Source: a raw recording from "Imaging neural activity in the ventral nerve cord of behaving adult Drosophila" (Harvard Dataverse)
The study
The authors open the dorsal thorax of tethered adult flies and use two-photon imaging to record nerve cord neurons while the fly behaves on an air-supported ball.

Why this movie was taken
It is one of many trials collected to find out what Moonwalker Ascending Neurons (MANs), which project from nerve cord to brain, encode; there is no control group. Adult female, MAN > GCaMP6s, tdTomato. Left: x-z cross-section of the neck connective; vertical is depth. The line labels a dorsal and a ventral pair; spots are not individually identified and may include other axons. Cyan is GCaMP6s (calcium), red is activity-independent tdTomato, white is both. Cyan rising relative to red reports calcium; shared shifts or changes suggest tissue motion, which is not corrected. 0.104 µm/px horizontally; depth scale and fly's left/right unknown. Right: infrared side view, one snapshot per frame, so steps and walking direction are unresolved; yellow tint marks pixels that moved during that frame; black where video is missing (available 0.8-245.4 s). 300 frames, 0.821 s apart, each the mean of 2 scans, smoothed. Air puffs at 167.8 and 170.3 s; otherwise behaviour is spontaneous.

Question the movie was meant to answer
Does calcium in the labelled axons change during the trial, and if so, how does it relate to the fly's movements?

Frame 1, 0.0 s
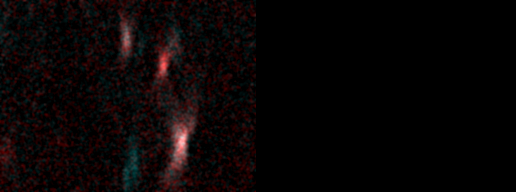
Moonwalker Ascending Neurons carry signals from the ventral nerve cord, which houses the leg motor circuits, up to the brain. Here their axons are cut in cross-section as they pass through the neck connective, so each should appear as a spot, stretched in depth mostly by the optics. In earlier activation work, MANs helped sustain backward walking, probably by suppressing forward walking, but that does not tell us what they report during natural behaviour. When an axon fires, calcium enters through voltage-gated channels and GCaMP6s brightens, then decays over a second or more. The trial can therefore follow bouts of activity, not single spikes or steps, during spontaneous movement and after the two late puffs.

Four main profiles stand out, two shallow and two deeper, plausibly the dorsal and ventral pairs if the upper edge is dorsal. They differ in reporter balance: one shallow and one deep profile carry both reporters, the other shallow one is mostly tdTomato, and the remaining deep one is dim and almost purely GCaMP6s. That last profile could be an axon expressing little tdTomato, or one outside the MAN set. Without a baseline, these ratios may reflect expression as much as calcium, and with no behaviour video yet, the fly's state is unknown.

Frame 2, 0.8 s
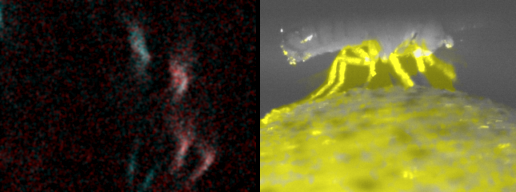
The fly is moving its legs vigorously against the ball, probably walking or pushing, and the tip of its abdomen is moving too while the rest of the tethered body stays still. Direction cannot be read, so this could be forward, backward or turning. In another imaging study MANs signalled pushing against the ball and backward walking most clearly, and forward walking more weakly (PMC10076225), so the kind of leg action matters here.

The shallow axons, probably the dorsal pair, may be carrying raised calcium during this bout. In one, GCaMP6s now outweighs tdTomato where the two were nearly balanced, and its mostly tdTomato neighbour has gained some GCaMP6s. The deep tdTomato-bearing axon shows no such gain. That would fit dorsal MANs reporting a leg or abdominal action to the brain, but one frame, with no resting baseline, makes this only a candidate response.

The connective itself is shifting, presumably pulled by leg and body effort. The shallow axons are displaced together, and both deep profiles appear twice with similar spacing, most simply the same axons caught at two positions in the averaged scans rather than new ones. Their dimming therefore need not mean calcium fell.

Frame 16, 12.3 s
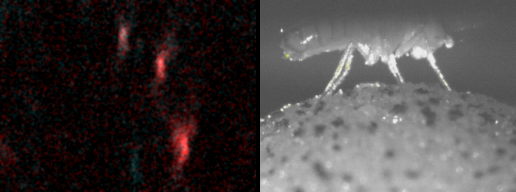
The shallow, probably dorsal axons undergo a clear calcium rise and fall within one bout of leg activity, and the rise coincides with movement of the abdomen tip. Their GCaMP6s peaks at 2.5 to 3.3 s, some five to six times higher relative to tdTomato than at 12.3 s. The abdomen tip moves from 0.8 to 3.3 s and is still by 4.1 s, just as the decline begins. Calcium then falls through 6.6 and 8.2 s although the legs still drive the ball, and by 10.7 s, with legs and ball still, tdTomato dominates both axons. Because tdTomato stays visible throughout, loss of focus cannot explain the drop.

Dorsal calcium is therefore not simply tracking leg movement. Firing may accompany abdominal bending, or an effort that also moves the abdomen, such as pushing, with slow GCaMP6s decay shaping the tail. One event cannot decide.

The deep tdTomato-bearing axon also responds: its GCaMP6s rises by about half to 3.3 s, falls well before the legs stop, and is lower still at rest. Its dim GCaMP6s-only neighbour is brightest at 6.6 s and fades once the fly is still.

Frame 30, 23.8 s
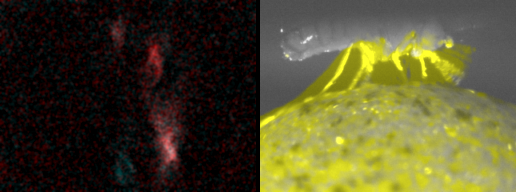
The deep tdTomato-bearing axon, probably a ventral one, now carries raised calcium during a second bout of leg activity, while the shallow, probably dorsal axons show no clear response. The fly rests until about 16 s, with only slight leg movement at 16.4 s. From 17.2 s its legs drive the ball, and they are still active at 23.8 s. The deep axon's GCaMP6s is up within 1 to 2 s, reaching more than three times its resting balance by 18.9 s, and stays up. The connective shifts again, doubling or smearing some profiles, but the changed balance persists across several positions.

Leg movement alone therefore does not explain the earlier dorsal rise. What is missing from this bout is the abdominal movement: the tip, active during the first dorsal rise, stays almost still here. The two axon types probably carry different information, ventral calcium following leg activity and dorsal calcium a rarer action.

The GCaMP6s-only deep profile keeps fading through the rest and brightens again with movement. It fades while the fly is motionless and its neighbour's tdTomato is steady, so some of this is probably calcium, though its rise during movement could include displacement.

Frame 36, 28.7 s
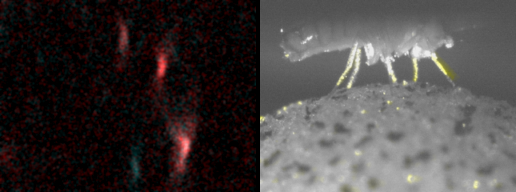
The deep tdTomato-bearing axon, probably a ventral one, stays calcium-rich while the legs drive the ball, then begins to lose calcium as walking ends. Leg and ball motion is strong through 27.9 s, but by 28.7 s the ball is nearly still and the legs move only slightly. The axon's GCaMP6s balance fluctuates but is high at 27.1 s, slips at 27.9 s and is lower at 28.7 s, while tdTomato remains bright. Dimming by tissue motion would not readily produce that shift. Firing has probably dropped, leaving residual calcium and slow GCaMP6s decay, though one nearly still frame cannot establish this.

The GCaMP6s-only deep profile, brighter from 24.6 to 27.1 s, also fades near the stop, making walking-linked calcium in it more plausible, though it still lacks its own reference.

The shallow, probably dorsal axons remain tdTomato-dominated, so neither sustained walking nor stopping evokes a rise like their first one.

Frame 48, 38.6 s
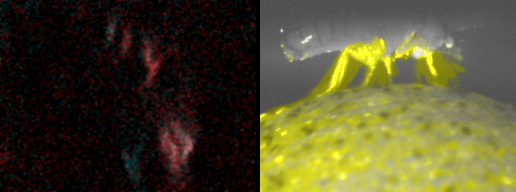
The deep tdTomato-bearing axon, probably ventral, finishes losing calcium during a pause and then regains it in a third bout of leg activity. While legs and ball are still at 30.4 and 32.0 s, tdTomato dominates it, which supports the decline I suspected at the stop. The legs drive the ball from 32.8 s, GCaMP6s rises clearly from 35.3 to 36.1 s, and it remains raised at 38.6 s. A lag of 2 to 3 s is longer than in the previous bout, so it reflects more than slow GCaMP6s accumulation; firing probably builds after the legs start. Repeating across rest and movement, the pattern strengthens a link with leg activity, although grooming or pushing at the ball cannot be fully excluded.

The shallow, probably dorsal axons stay low through the bout. At 38.6 s one appears twice as the connective shifts, with one copy richer in GCaMP6s. The abdomen tip starts to move in this same frame, as it did during the first dorsal rise, so this could be the beginning of a calcium rise, or another fibre drawn into the plane. The GCaMP6s-only profile is only slightly brighter than at rest and smears with the motion, so this bout adds little support for walking-linked calcium there.

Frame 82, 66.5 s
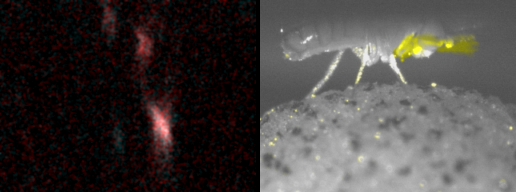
The shallow, probably dorsal axons rise twice, weakly and then strongly, each time with abdominal movement. The abdomen tip moves from 38.6 to about 45 s. At 39.4 s, as the legs stop, both dorsal axons gain GCaMP6s to about a third of their first peak, and the deep, probably ventral axon brightens sharply too. All three then lose calcium at rest although the abdomen goes on moving, so abdominal movement alone does not keep dorsal calcium up.

The next bout begins at 44.3 s and raises the deep axon by 46 s without a strong dorsal response. Dorsal calcium climbs only at 50.1 s, together with a new movement of the abdomen tip, and peaks at 51.7 s. It is partly down at rest by 57.5 s and near baseline by 61.6 s, when the legs are moving again. The paired rise and decay suggest shared input tied to a particular action, not walking vigor.

By 66.5 s the forelegs are lifted and moving before the head while the ball is still, probably grooming. The deep axon is gaining calcium, so it may respond to leg actions beyond walking, while dorsal calcium stays low. The GCaMP6s-only profile was visible at rest at 43.5 s, weakening its walking link.

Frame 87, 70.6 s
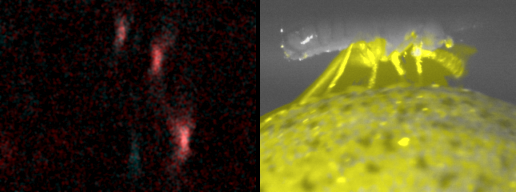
The deep, probably ventral axon gains and then loses calcium while the forelegs work alone. From 66.5 to 68.9 s the forelegs sweep in front of and below the head, probably grooming or rubbing, while the other legs stand on a still ball. The axon's GCaMP6s keeps rising relative to tdTomato to a peak at 67.3 s, about one and a half times its level as the walking-like bout ended, and is back near that level by 68.9 s. Residue from the preceding bout would only have decayed, so this axon probably responds to foreleg action or the change of posture that starts it. The connective is strongly displaced at 66.5 and 67.3 s, but the balance is still raised at 68.1 s, when the shift has largely relaxed. Foreleg movement does not keep it high, so firing may favour the start.

By 69.8 s all the legs are moving, and by 70.6 s they drive the ball hard, probably walking. The deep axon has not yet risen again, which fits the lag seen in the third bout, but could also mean this onset recruits it weakly. The dorsal axons stay tdTomato-dominated and the abdomen still through the transition, so starting to move is not by itself their trigger.

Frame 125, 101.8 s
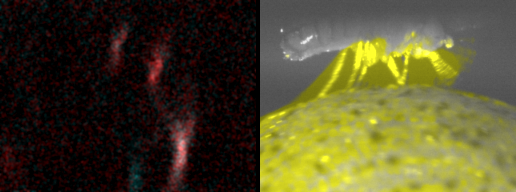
The deep and shallow axons respond in turn, and each dorsal step comes with abdominal movement. The deep, probably ventral axon is strongly GCaMP6s-rich by 75.5 s during walking-like movement while dorsal calcium is low, which favours a lagged rise over the weak recruitment I considered at 70.6 s. The abdomen tip then moves at 78.0 to 78.8 s and both shallow, probably dorsal axons jump together, reaching a plateau by 79.6 s. A second abdominal movement at 85.4 to 86.2 s accompanies a second step, to a peak at 87.0 s. The connective shifts at 86.2 s, but the rise outlasts the shift, so motion does not explain it. The exception is 82.1 s, when the tip moves without adding dorsal calcium.

Legs and ball stop from 87.8 to 90.3 s. Dorsal calcium declines slowly through this rest and the short bout that follows, and is gone at rest by 96.8 s. The deep axon falls to tdTomato dominance during the same rest. When the legs restart at 91.1 s it is still low, as expected from its lag, and it recovers modestly before they stop again. It regains more in new leg movement at 101.8 s, without a dorsal rise and with the abdomen still.

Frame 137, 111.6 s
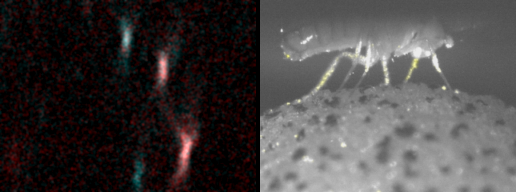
The shallow, probably dorsal axons have another large calcium rise, starting within ongoing leg movement and again together with movement of the abdomen tip. At 103.4 s the tip moves and each dorsal axon appears as a tdTomato-richer and a GCaMP6s-richer copy. With two scans averaged, this may be the same axon caught before and during the rise. Both are strongly GCaMP6s-rich from 104.3 s and the stronger responder peaks at 105.9 s, after the tip has quietened. The tip moves again, less, at 108.3 s, when motion doubles the axons; both copies of the stronger responder stay GCaMP6s-rich, so displacement does not explain its response. Calcium declines from 110.0 s with the legs still driving the ball, and is only partly cleared at rest by 111.6 s.

This strengthens the abdominal link, though as correlation: abdominal bending, or an effort such as pushing that also moves the abdomen, could be what the dorsal axons report.

The deep, probably ventral axon is raised by 102.6 s, before the dorsal pair, dips at 105.9 to 106.7 s as leg movement briefly slackens, peaks near 109 s and falls again at rest. It follows leg activity better than the dorsal pair does.

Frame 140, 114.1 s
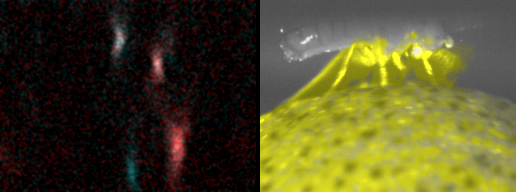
Both axon types are still clearing calcium as the fly goes from rest into a new bout, and neither has yet responded to it. The legs and ball are still at 112.4 s, the legs begin to move at 113.3 s, and by 114.1 s they drive the ball hard, probably walking. Across that onset the deep, probably ventral axon goes on losing GCaMP6s relative to a bright tdTomato signal. This matches the delayed rise seen in earlier bouts, although it is too soon to tell delay from no recruitment.

The stronger shallow, probably dorsal axon drifts from GCaMP6s-rich toward an even balance, while its neighbour stays mostly tdTomato. This is probably the tail of the fourth rise. Its slowness suggests lingering calcium or some continued firing as well as GCaMP6s decay. The lack of a fresh increase again argues that starting to move does not itself trigger the dorsal axons.

The GCaMP6s-only profile fades and returns as the connective shifts, so I read no calcium change there.

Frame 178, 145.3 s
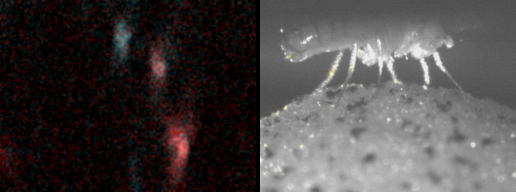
The shallow, probably dorsal axons rise again three times, each with abdominal movement, while the deep, probably ventral axon follows a different course. The abdomen tip moves at 116.6 to 117.4 s, with the legs driving the ball, and dorsal GCaMP6s doubles by 117.4 s and peaks at 118.2 s. A brief halt at 119.0 s therefore follows the rise rather than causing it. Calcium is largely cleared at rest by 124.8 s.

The legs work again from 129.7 s, but for about 4 s all tdTomato-bearing axons stay tdTomato-dominated, so leg activity can recruit even the deep axon weakly. The abdomen tip moves at 133.8 to 134.6 s and dorsal calcium jumps; it moves again, for longer, from 137.9 to 141.2 s and dorsal calcium climbs further, to its highest so far at 139.6 s. The deep axon reaches its own highest level near 141 s. The two types thus do not strictly alternate; inputs probably overlap when actions coincide, with slow GCaMP6s decay widening the overlap.

At rest by 145.3 s the deep axon is falling but still about twice its level at 129.7 s, and the stronger dorsal axon remains well above its own.

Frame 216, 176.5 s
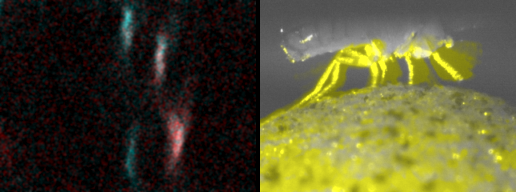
The shallow, probably dorsal axons enter another large calcium rise after the air puffs, but not promptly. The fly has rested since 158.5 s, with tdTomato dominating every axon that carries it by 165.8 s. Its legs are moving by 168.3 s, about half a second after the first puff, so the puff probably started this bout, although similar bouts arise spontaneously and this is one test. The deep, probably ventral axon triples its GCaMP6s balance by 169.9 s, to a moderate level. The dorsal axons stay tdTomato-dominated through 175.7 s of vigorous movement. At 176.5 s, more than 8 s after the first puff, the abdomen tip moves and both become GCaMP6s-rich within one frame, so they report a later action rather than the puff.

The deep axon also gains GCaMP6s in the bout from 147.8 s, peaking near 151 s while dorsal calcium is low, and is back to baseline by 160.9 s. A smaller dorsal rise at 155 to 158 s has little abdominal tip movement and accompanies halting leg movement, so dorsal responses are graded and need not involve visible bending.

The GCaMP6s-only profile fades over seconds after 158.5 s while the fly is still, so its brightening in movement is probably partly calcium.

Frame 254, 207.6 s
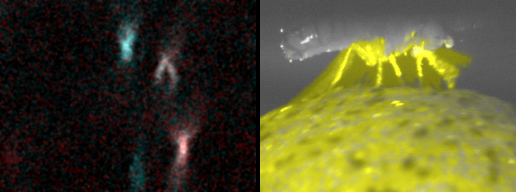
The shallow, probably dorsal axons finish the rise that followed the puffs, then produce one of their largest yet, with no puff to prompt it but again with abdominal movement. Their calcium peaks at 177.3 s, is partly down at 181.4 s while the legs still work, and at rest by 187.1 s tdTomato dominates all three axons that carry it. A short bout to 192.1 s and the first 4 s of another, from 196.2 s, leave them low with the abdomen nearly still. The abdomen tip then moves from 200.3 to 202.7 s; dorsal GCaMP6s climbs from 201.1 s and is maximal by 202.0 s. An appendage, probably a foreleg, sweeps ahead of the head only at 202.7 s, too late to be the trigger. By 207.6 s the stronger responder remains calcium-rich; its neighbour, split by motion, is near balance in both copies, so its fall is probably real.

The deep, probably ventral axon gains modestly by 192.1 s and falls in the pause that follows. It is still low at 197.0 s, just after the legs restart, but also at 199.5 s, so recruitment is slow here; it peaks at 203.6 s. The GCaMP6s-only profile almost vanishes at rest and returns with movement, supporting a movement link, although it lacks a reference.

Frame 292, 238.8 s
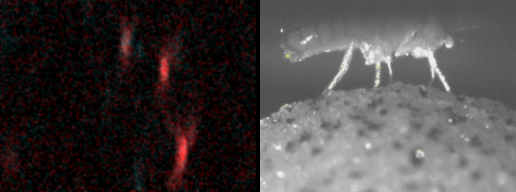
The shallow, probably dorsal axons rise twice in two bouts, each time with abdominal movement, while the deep, probably ventral axon rises and falls with each bout. At rest at 212.6 s tdTomato dominates all three axons that carry it. The legs start at 213.5 s, and the deep axon more than doubles its GCaMP6s balance by 215 s with dorsal calcium still low. The abdomen tip then moves at 217.5 s, and by 218.3 s both dorsal axons are rich in GCaMP6s, near their highest level, as the movement winds down.

The fly then rests for about 4 s. The deep axon falls back to baseline, while dorsal calcium declines only slowly and is still high at 222.5 s; a large peak clearing slowly explains this without continued firing. As the next bout begins, the abdomen tip moves at 223.2 to 224.1 s and dorsal calcium rises again. The deep axon, low in both motion copies at 223.2 s because the fly had been resting, climbs from 225 s, stays raised to the end of the bout and is still calcium-rich at 233.9 s.

The GCaMP6s-only profile fades from 233.9 to 238.8 s while the fly and connective are still, along with the deep axon, making real calcium more likely than motion; it may be a second ventral axon with little tdTomato.

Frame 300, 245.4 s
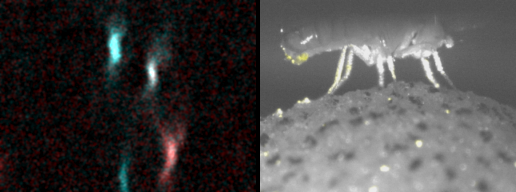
The shallow, probably dorsal axons enter another large calcium rise as walking-like movement winds down, not when it begins, and it starts with abdominal movement. The legs drive the ball from 239.7 to 242.9 s with the abdomen nearly still, and both axons stay low. At 243.8 s the abdomen tip moves strongly and each dorsal axon appears as a tdTomato-richer and a GCaMP6s-richer copy, probably caught before and during the rise. By 244.6 s both are GCaMP6s-rich and leg movement has eased; at 245.4 s legs and ball are nearly still, the abdomen still moves, and their balance has levelled off. Which came first is unresolved at this frame rate. Slowing by itself is an unlikely trigger, since the stop at 28.7 s, without abdominal movement, evoked no such rise. Abdominal bending, or a pushing effort that includes it, fits better, as a correlate rather than a proven cause.

The deep, probably ventral axon is low for the first 2 to 3 s of the bout, rises by 242.9 s, peaks near 244.6 s and is falling at the stop. The GCaMP6s-only profile instead brightens through the stop, so its similarity to that axon at 238.8 s looks less secure, although the connective has shifted.

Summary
Moonwalker Ascending Neurons carry nerve cord signals to the brain, and their neck axons show at least two calcium patterns here. At rest, tdTomato dominates the axons that carry it (160.9, 165.8, 212.6 s). Both shallow, probably dorsal axons then fill with calcium together in large steps, near 2.5, 51, 79, 86, 104, 117, 135, 139, 177, 202, 218, 224 and 244 s, with smaller rises at 39.4 and 155 s. They clear over several seconds, a mix of falling activity and slow GCaMP6s decay. Every large step comes with movement of the abdomen tip in the same frame or the one before. The deep tdTomato-bearing axon, probably ventral, gains calcium in most bouts of leg activity (18.9, 36.1, 75.5, 151, 215 s), usually after 1 to 4 s, and loses it at rest. The two types overlap (140.3 s) or rise separately (75.5 against 79 s), as separate inputs would predict.

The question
Calcium clearly changes; its relation to movement is partly answered. Frame by frame, dorsal calcium gain follows abdominal movement (correlation 0.61; no more than 0.17 when the traces are shifted in time) much better than leg movement (0.24). Another trial from the same fly gives 0.59; a trial from a second fly, with a different set of profiles, was weaker and inconclusive. Vigorous leg movement without abdominal movement leaves the dorsal axons low (18 to 28, 169 to 175, 240 to 243 s), so they report neither leg movement as such nor its onset. The ventral-type axon follows leg activity better, but falls within a bout (3.3 to 8.2 s), stays low for 4 s of movement from 129.7 s, and rises briefly when only the forelegs move (67.3 s). Walking direction is unreadable. The first puff probably started a bout, but the dorsal rise came more than 8 s later.

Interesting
1. Dorsal calcium may report abdominal bending, or a whole-body effort that includes it; MANs signalled pushing and backward walking in another study (PMC10076225). The association is well supported, the cause is not: slow abdominal movement at 41 to 45 s came with falling calcium, and the 155 s rise lacked it. 3D tracking of legs and abdomen, aligned to rise onsets, would test it.

2. One dorsal axon is always more GCaMP6s-rich, by roughly one and a half to two times at rest and at peaks alike. This could be unequal expression or side-biased firing during turning. The constant bias favours expression. Motion-corrected ratios compared with turning direction would separate them.

3. The GCaMP6s-only deep profile repeatedly fades over seconds while the fly is still (12 to 16, 158 to 161, 234 to 238 s), so it probably carries a real calcium signal. It could be the second ventral axon with little tdTomato, or another neuron. Tracing it to its cell body, or single-cell labelling with a stronger reference, would identify it.

